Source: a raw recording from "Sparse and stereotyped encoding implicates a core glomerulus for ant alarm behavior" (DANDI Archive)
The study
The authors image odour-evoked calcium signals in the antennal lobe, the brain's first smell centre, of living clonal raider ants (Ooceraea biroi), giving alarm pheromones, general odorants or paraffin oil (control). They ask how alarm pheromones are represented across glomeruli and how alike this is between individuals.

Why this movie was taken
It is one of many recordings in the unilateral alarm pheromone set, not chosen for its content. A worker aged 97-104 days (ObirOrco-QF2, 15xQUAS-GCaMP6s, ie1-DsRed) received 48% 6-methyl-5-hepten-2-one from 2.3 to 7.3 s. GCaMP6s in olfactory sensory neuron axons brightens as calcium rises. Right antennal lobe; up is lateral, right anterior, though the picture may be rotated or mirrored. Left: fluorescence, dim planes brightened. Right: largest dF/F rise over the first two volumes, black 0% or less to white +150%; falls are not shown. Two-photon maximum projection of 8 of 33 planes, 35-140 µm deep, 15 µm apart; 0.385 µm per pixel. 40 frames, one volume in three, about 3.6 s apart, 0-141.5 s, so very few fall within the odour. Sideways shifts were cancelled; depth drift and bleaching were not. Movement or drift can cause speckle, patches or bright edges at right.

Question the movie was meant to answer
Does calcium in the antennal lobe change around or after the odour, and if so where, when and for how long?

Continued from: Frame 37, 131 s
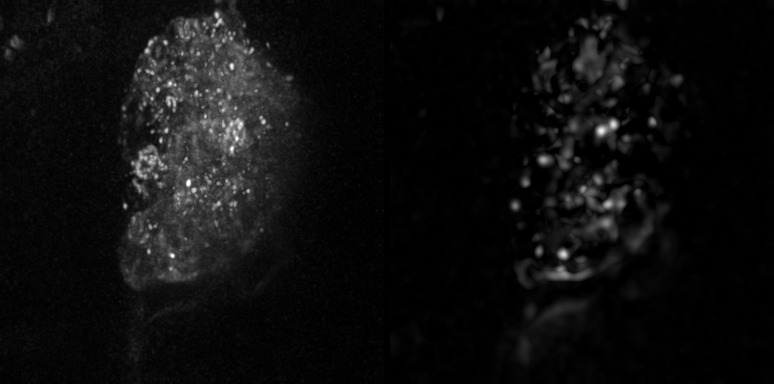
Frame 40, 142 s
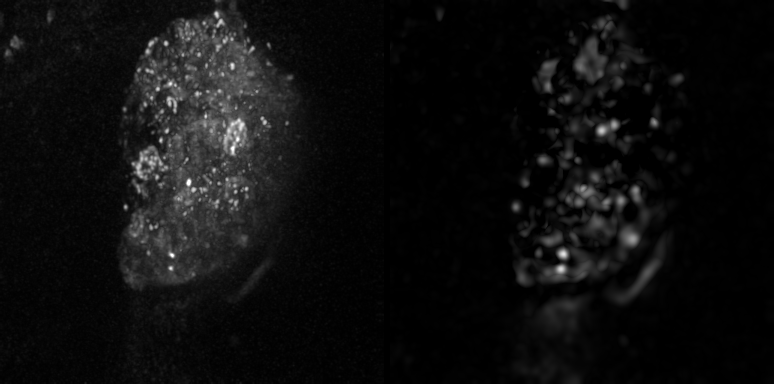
The brain is still moving in depth as the recording ends, about 134 s after the odour stopped, and the medial signals again follow that movement. The anteromedial band left by 134 s; by 138 s both medial spots and their specks had gone, along with most of the border line. All partly returned at 142 s as the oblique outside strand strengthened. Repeated axon firing would not bring that strand into view, so tissue crossing the sampled planes is more likely.

A rounded anteromedial rise at 142 s could be a small glomerulus firing, but fainter patches came and went at the same place at 36, 47 and 109 s, and it arrived with the strand, so it is probably the same structure re-entering a sampled plane. The anterior rimmed glomerulus dimmed and re-brightened without a whole-glomerulus dF/F rise.

The lateral patch persists, joined again since 134 s by the posterolateral one that first appeared at 65 s and had been lost by 123 s. Having lasted nearly the whole recording, with dips shared by distant sites, it probably reflects lasting displacement. No odour-locked response is established, though a brief one could be missed between sparse frames or hidden by movement.

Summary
In the antennal lobe, olfactory sensory axons deliver odour signals to glomeruli; in insects generally, axons sharing a receptor converge on one glomerulus. When they fire, calcium enters their terminals and GCaMP6s brightens.

At 0 s the resting axons showed many bright specks and two conspicuous rimmed glomeruli. By 4 s, just over a second into the odour, specks had been replaced and tissue beyond the medial end had appeared, so the brain had probably moved in depth; it never returned to its 0 s arrangement. It then shifted repeatedly, with slow drift underneath. The medial lobe at 127 s was nearly a copy of 25 s, with the same two spots, band and strand, and largely collapsed again by 131 s. A lateral patch reached about 44% by 11 s and lasted to the end, but dipped to 16% at 58 s and 25% around 109 s. The anterior rimmed glomerulus rose late, to about 29% at 15 s and 38% at 29 s, then faded to about 11% by 58 s. No glomerulus showed a clear uniform rise and decay tied to the odour.

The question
This movie does not establish an odour response, and answers the question at most partly. The dF/F map changes from 4 s until 142 s, mainly as scattered spots, medial patches and borders, and most follow tissue entering or leaving view. There are two candidates. The lateral patch grew at the right time (4, 7 and 11 s), but it outlasts the odour by over 130 s and its dips at 58 and 105-112 s are shared with a rise on the posterior glomerulus, so displacement is likelier. In the same ant's 3% recording, this region also switches on, off and on again within seconds. The anterior rimmed glomerulus rose across much of its area and decayed, but it was near 10% during the odour, peaked more than 20 s after it and fluctuated with the movement; a second 48% recording from this ant shows only a weak, wandering rise there. A weak or brief response cannot be excluded: only the 4 and 7 s frames fall within the odour, most planes are absent and movement could hide it. Sparse responses are expected, since few of about 500 glomeruli respond to other alarm pheromones in this species (PMC11265976).

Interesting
First, the brain revisits similar positions; the medial lobe at 25 s and 127 s looks almost alike. This suggests muscle contraction or haemolymph pumping on top of a slow drift. I am fairly confident of the movement, but not its cause. It need not be the odour: in this ant's other 48% recording the speck pattern already changed between two volumes before the odour. Imaging all planes faster while filming the antennae and mouthparts, with paraffin-oil trials, would test this.

Second, the anterior rimmed glomerulus stayed raised for about 30 s after the odour. Late firing, lingering odour or better sampling of its rim could each explain it, and I lean only slightly toward sampling. Repeated odour and paraffin-oil trials with this glomerulus tracked in three dimensions would decide.

Third, bright specks fill much of the lobe, and two of them, each about 2 µm wide, appeared suddenly (at 15 s and 83 s) and then faded over about 20 s and nearly a minute, largely regardless of the movement around them. They could be single varicosities clearing calcium, or varicosities or granules drifting slowly through a plane; I cannot choose. Age alone need not raise the signal, since lobe GCaMP6s fluorescence did not differ between young workers and older ones of about two months (PMC11265976). Fast imaging of single specks, with spectral imaging and synaptic staining, would separate these.

